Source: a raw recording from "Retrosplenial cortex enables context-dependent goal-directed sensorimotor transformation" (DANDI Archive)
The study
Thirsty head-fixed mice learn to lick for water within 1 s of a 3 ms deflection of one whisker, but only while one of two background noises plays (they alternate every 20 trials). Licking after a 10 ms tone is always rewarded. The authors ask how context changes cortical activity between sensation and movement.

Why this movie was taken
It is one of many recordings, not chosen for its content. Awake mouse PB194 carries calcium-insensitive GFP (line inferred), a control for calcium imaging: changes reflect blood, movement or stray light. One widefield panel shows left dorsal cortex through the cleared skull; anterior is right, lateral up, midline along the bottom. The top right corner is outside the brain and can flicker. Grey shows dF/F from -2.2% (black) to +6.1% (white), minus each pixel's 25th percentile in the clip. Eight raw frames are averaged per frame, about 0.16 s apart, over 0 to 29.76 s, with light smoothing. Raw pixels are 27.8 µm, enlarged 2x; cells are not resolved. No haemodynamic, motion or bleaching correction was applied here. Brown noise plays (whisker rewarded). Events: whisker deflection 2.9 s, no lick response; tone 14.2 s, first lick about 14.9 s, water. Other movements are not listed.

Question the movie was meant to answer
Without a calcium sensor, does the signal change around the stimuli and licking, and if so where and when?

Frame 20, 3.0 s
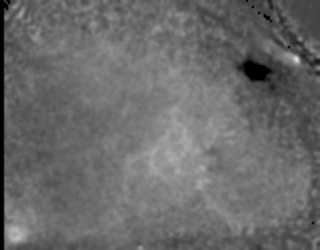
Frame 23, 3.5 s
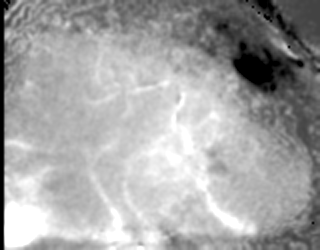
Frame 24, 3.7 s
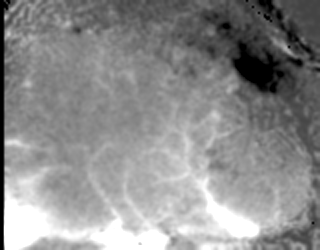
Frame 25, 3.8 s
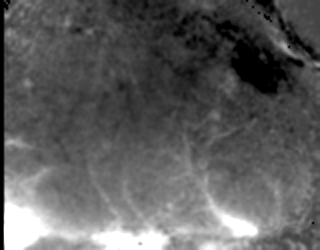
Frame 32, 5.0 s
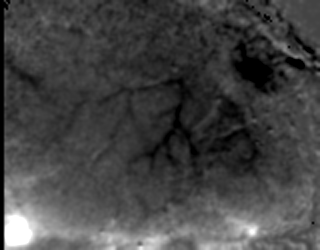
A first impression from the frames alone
Calcium-blind cortex brightens by several percent within 0.6 s of an unlicked whisker deflection. Frames show: tissue and surface vessels brighten steeply between 3.0 and 3.5 s, then fade from 3.7 s. Established: slow functional hyperaemia should dim GFP, and later. Inference: a movement- or pressure-linked loss of blood, perhaps with focus change, makes an early positive transient that could pass for sensory-evoked calcium in an uncorrected recording. It falls inside the 1 s response window, so excluding only late signals would not remove it. It does not look focal to barrel cortex, and one trial cannot show that the whisker triggered it.

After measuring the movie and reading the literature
Brain veins pale just after a whisker flick
In one trial of one mouse whose brain glow cannot report nerve activity, the imaged cortex brightened by about 3.5% within 0.65 s of an unlicked whisker flick, midline veins leading and artery-like vessels then darkening, which is most simply read as blood shifting with an unmeasured movement.

What is missing comes first. There was no movement video, no blood-sensitive channel and no trial average, and the repeat that could be checked failed: a cortex-wide pulse above 3% followed 1 of 2 unlicked whisker trials in GFP mice.

The event itself is real. GFP does not report calcium, so brightness should follow blood, movement or light (record). Cortex is flat in the frame just after the deflection at 2.9 s, then climbs over four frames to 4.2%, about 3.5 points above baseline, and is below baseline by about 4.0 s. It is the steepest rise in the clip and is not centred on barrel cortex.

The order is informative. Midline draining veins and a posterior patch brighten first, as patches at the skull edge switch. A broad pulse follows and peaks near 3.5 s. It collapses, and an artery-like tree darkens while the veins stay bright. The changes sit on vessel centre-lines, so sideways shift does not explain them; focus was not testable. Fixed baseline subtraction and eight-frame averaging cannot create this time course. The natural reading is a twitch or arousal change that moved blood out of the venous side, followed by arterial dilation. That cause is inferred.

Several measurements point the other way. Cortex had started rising before the stimulus. Arteries hardly brightened relative to their surround during the pulse, so arterial narrowing is not shown. Comparable rises occur without a listed stimulus in 2 of 3 other GFP clips.

The vein component holds up better. With masks taken from non-stimulus frames, 4 of 11 stimuli exceeded the 95th percentile of random times: 4 of 7 whisker trials, including both unlicked ones, and 0 of 4 tones. The single no-stimulus trial showed nothing. The test was post hoc, trials are not independent, and veins also brighten spontaneously.

The paper concentrates on the first 120 ms and reports no such sensory pattern in controls. Our first post-stimulus frame agrees. The observation concerns later times in single trials and does not undermine the published claim.

Nearest in print is a rapid haemoglobin fall in draining veins before arterial filling in running mice (PMC11931294). GFP brightening at running onset is known (PMC12119086). An earlier whisker-task study saw positive midline signals in tdTomato mice but no clear whisker response (PMC8285666). What is added is one vivid example after a brief unlicked cue. Averages of control-mouse miss and no-stimulus trials, with video, would settle it. The roughly 50 Hz raw rate allows a laser session; timing argues against laser light.

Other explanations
1. Spontaneous haemodynamic pulse that fell after the whisker by chance (about 30% for the cortex-wide pulse; less for the vein part). For: pre-stimulus rise; similar rises without a listed stimulus in PB191 (2.7% at 12.5 s) and PB194's other session (2.5% at 25.8 s); absent at PB193 10.0 s. Against: largest rise in its clip; veins at the top percentile of random times.
2. Brain movement or focus change adding brightness (about 35% as contributor, 10% as sole cause). For: edge patches switch; PB193 frame 69 has sharp vessel edges. Against: no sideways-shift signature, ordered arterial darkening afterwards. Focus untested.
3. Stray or laser light (about 4%). For: 1,496 raw frames in 29.76 s is about 50 Hz, the rate Methods give for combined imaging and optogenetics, though the file states 100 Hz. Against: Methods give pulses from 10 ms before to 1 s after the stimulus, whereas this peaks at 0.6 s and is gone by 1 s; no local spot; no such pulse at the tone.
4. Lamp intensity fluctuation (about 3%). For: the frame 23 step is broad. Against: it weakens towards the edges (top strip +0.76, right strip +0.44, cortex +1.71), and does not explain the vessels. Not directly tested.
5. Calcium as the fluorescence source (about 1%): excluded if the GFP label is right, and not focal. Neural drive of vessels remains possible.
6. Autofluorescence or pH (about 2%): does not predict the vessel pattern; not tested.

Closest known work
Nearest: PMC11931294 (Eyre 2025, passages opened). Same: at locomotion onset, total haemoglobin falls fast in midline draining veins before arteries fill, regardless of movement size. Differs: running, haemoglobin imaging, one-region window; no brief cue, no cortex-wide pulse in the part read.
PMC8285666 (Esmaeili 2021, passages opened). Same: whisker task with a calcium-independent control; some positive intrinsic signals in midline and frontal regions of tdTomato mice. Differs: the short whisker stimulus evoked no clear response in tdTomato mice, which goes against a reliable whisker-evoked signal; no vein-to-artery order in the passages read.
PMC12119086 (Yogesh 2025, passages opened). Same: apparent GFP fluorescence rises about 1% at locomotion onset, widefield GFP also responds; attributed to haemodynamic occlusion. Differs: running and visual stimuli.
PMC8802326 (review, passages opened). Same: fidgets drive haemodynamics; twitches raise intracranial pressure. Differs: no such recording.
Left as new: one example of the vein-first sequence, with a broad pulse, after a brief cue with no recorded lick.

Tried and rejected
Lateral motion as main cause (gradient fit at most 1% of variance). Focal barrel response. Reliable cortex-wide pulse after unlicked whisker trials (1 of 2). Dark anterior patch as a linear proxy for cortex brightness (r 0.1). The first vein test chose its mask partly from post-stimulus frames and was circular; a check used other frames and was weaker, with PB194's other session dropping out and tones at 0 of 4. General cue response of the veins: not kept, because tones fail individually. GCaMP6f movies cannot test this. Searches for movement-linked brain motion and pressure found no matching mouse paper.

